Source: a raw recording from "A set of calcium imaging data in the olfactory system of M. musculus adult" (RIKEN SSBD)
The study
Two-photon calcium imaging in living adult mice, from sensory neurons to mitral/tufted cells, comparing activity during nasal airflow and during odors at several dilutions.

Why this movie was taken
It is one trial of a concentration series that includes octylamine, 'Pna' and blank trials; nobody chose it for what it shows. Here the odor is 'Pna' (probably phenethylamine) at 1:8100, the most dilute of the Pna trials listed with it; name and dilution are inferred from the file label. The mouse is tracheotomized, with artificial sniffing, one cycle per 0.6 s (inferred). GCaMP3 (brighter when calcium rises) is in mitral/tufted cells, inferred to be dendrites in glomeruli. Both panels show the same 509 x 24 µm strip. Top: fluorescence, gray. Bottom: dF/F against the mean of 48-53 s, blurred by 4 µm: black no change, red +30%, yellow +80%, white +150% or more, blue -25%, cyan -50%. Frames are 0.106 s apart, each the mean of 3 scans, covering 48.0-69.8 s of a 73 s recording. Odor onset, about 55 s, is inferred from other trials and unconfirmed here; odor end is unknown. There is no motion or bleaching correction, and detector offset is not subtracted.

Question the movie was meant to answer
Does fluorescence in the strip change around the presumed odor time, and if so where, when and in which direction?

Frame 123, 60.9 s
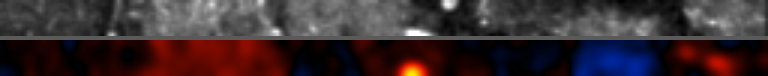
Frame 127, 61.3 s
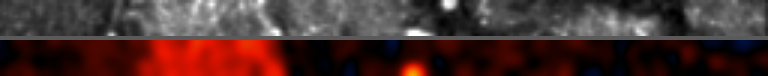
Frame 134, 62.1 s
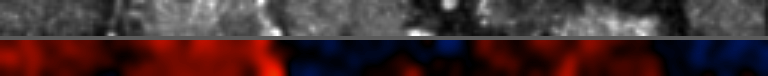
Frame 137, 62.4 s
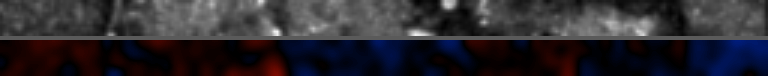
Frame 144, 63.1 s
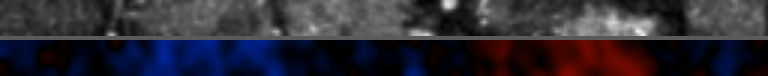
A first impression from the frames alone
Closing calcium surge in the airflow-following tufts as the other odor effects end. Seen: after five sniff transients easing to about 14%, one due transient jumps to 27% at 61.3 s and about 51% by 61.5 s. It fills the patch to its border and is gone by 62.4 s. The active branches fade and the suppressed patch first touches baseline in the same step. From the notes: two stronger trials of this odor end with 53-54%, and the no-odor trial has no such peak. The size hardly changes with dilution, as if set by release of a held-back response rather than by odor amount. Inference: the odor recruits inhibition or antagonises receptor drive in this glomerulus, and its removal unmasks a common airflow or solvent drive. A true OFF input, or a pressure change at odor-valve closure, are alternatives. Odor end is unknown.

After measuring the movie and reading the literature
One-sniff surge when odor ends resembles no-odor onset
As the effects of this odor lift, one patch of a mouse's smell-processing area brightens strongly for a single sniff, in all three trials of the odor examined, much as it does when the one odorless trial starts; whether the odor had been holding that response back is untested.

The cause is untested: no valve log, varied odor duration, repeated blanks, input imaging or inhibition block is available.

The surge itself is real. In the patch beside the dim left neuropil, sniff-linked peaks fall to 13%, then one due sniff reaches 51% at 61.55 s on the display scale and is gone by 62.4 s. It appears in 3 of 3 Pna trials (51, 54, 53%), each on its own sniff phase, at the close of 0 of 1 blank, and only as a small step in 1 octylamine trial. Lateral motion, duplicates, saturation, scan averaging and blur do not explain it. It coincides with the first lifting of suppression in a right-hand glomerulus.

The first reader missed that the blank is not silent. The same patch opens at 38% on one sniff and adapts to 18%. Something common to delivery therefore excites it. In 3 of 3 Pna trials that opening is smaller. The surge's one-sniff step (35, 43, 40%) equals the blank's opening step (37%), and the left neuropil steps agree too (10-13% against 13%). Whole-strip step profiles correlate 0.92-0.95, beyond any of 17 other sniff steps per trial (maximum 0.73). The blank response is still present when Pna effects lift and ends with the surge's shoulder.

I infer, at 0.45, that Pna held back this common drive and that its departure exposed it. Several measurements cut against this. Over the left half of the strip, the ongoing odor map fits the surge as well as the blank does, so much of the match is simply the patch lighting up. Inside the patch, and in the left neuropil alone, the match does not beat the null; for all tissue outside the patch it does not either. It does only when other odor-responsive areas are also left out (0.90-0.91 against at most 0.81). The suppressed glomerulus rises at the surge but not at the blank's opening. Octylamine also lacks the large opening response, and if file numbers give trial order the blank came first, so session adaptation could explain the smaller openings.

The main rival, at 0.28, is plumbing: switching from odor to a clean or solvent line would give a fresh blank-like onset of fixed size. Rebound without a common drive is possible (0.16), since OFF rebounds are known in mouse bulb, but the patch stays above baseline during Pna. If suppression is real, receptor antagonism or reduced input is plausible; M/T calcium cannot tell.

The nearest paper opened is PMC13066794. What remains is the single-sniff, dose-flat surge resembling one blank's onset, in one patch of one mouse. The probable source paper could not be read.

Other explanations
1. Delivery switch (about 0.28): at odor end the line changes to a clean or solvent stream, so the surge is a fresh ON response. For: step equal to the blank onset step, flat with dose, no change when blank follows blank. Against: the blank response is already present during the blank and ends when the surge shoulder ends; octylamine's closing step is small. Not excluded.

2. Post-inhibitory rebound or true OFF input without a common drive (about 0.16). For: known in mouse bulb; the right-hand glomerulus overshoots after Pna and octylamine (12-27%). Against: the patch is above baseline during Pna (+10-11%), and step size and surrounding pattern resemble the blank onset.

3. Pressure or flow pulse at odor-valve closure (about 0.07). For: locked to odor end, dose-independent. Against: absent at the end of 1 of 1 blank.

4. Low-dose agonist, high-dose blocker, excitatory on washout (about 0.03). Against: same size and sniff after 1:100 and 1:8100.

5. Imaging or processing artefact (about 0.01). See tried_and_rejected.

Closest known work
NEAREST: PMC13066794 (opened by passages; post-odor dynamics in mice and locusts, 2026). Same: mouse bulb glomeruli show OFF responses, including rebound excitation after suppression. Differs: persistent population patterns at fixed concentration; the passages read do not compare an OFF response with a blank onset, and concentration scaling is left open. What remains new here: a one-sniff OFF surge, flat over 81-fold dilution in 3 trials, with the step size and surrounding pattern of one blank's onset.

PMC3578271 (opened): juxtaglomerular neurons with OFF responses that move with odor duration; different cells, no blank drive in the passages read.

PMC6397952 (opened): M/T cells signal concentration decrements within a sniff; there it scales with step size, here it is flat.

PMC7335155 (opened): antagonism is common in mouse sensory neurons; no release surge in the passages read.

PMC8059884 (opened): M/T suppression mostly mirrors reduced glutamate input; no offset unmasking in the passages read.

PMC13116878 (opened): summarises airflow-driven glomerular activity, citing Iwata 2017.

PMC5676773 (opened; Drosophila): word search for offset/rebound found no match.

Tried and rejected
Raw-data handling: each frame averages 3 scans (0.106 s) and the map is blurred by 4 um. This can blunt and widen a transient but cannot create a 0.6-0.9 s surge over an 80 um patch while the middle neuropil stays flat (-0.1 to -1.6%). The 48-69.8 s excerpt contains the whole event. The 48-53 s baseline and unsubtracted offset change percentages, not its presence (gray panel shows it). Blur does inflate pixel correlations, so sniff-step nulls were used. Axial motion is not measured. Lateral motion, duplicates, saturation: rejected. Surge at every valve closure: not seen in the blank, small in octylamine. Fixed clock time ignoring sniffs: rejected, 1:2700 is 0.31 s later with its later phase. Ordinary sniff map: the 50.8 s map correlates only 0.26-0.40. Ongoing odor map alone over the whole strip: R2 0.28-0.43, against 0.89-0.92 when the blank opening is added. Fine-scale map identity within the patch: not supported. A sixth movie could not be opened.

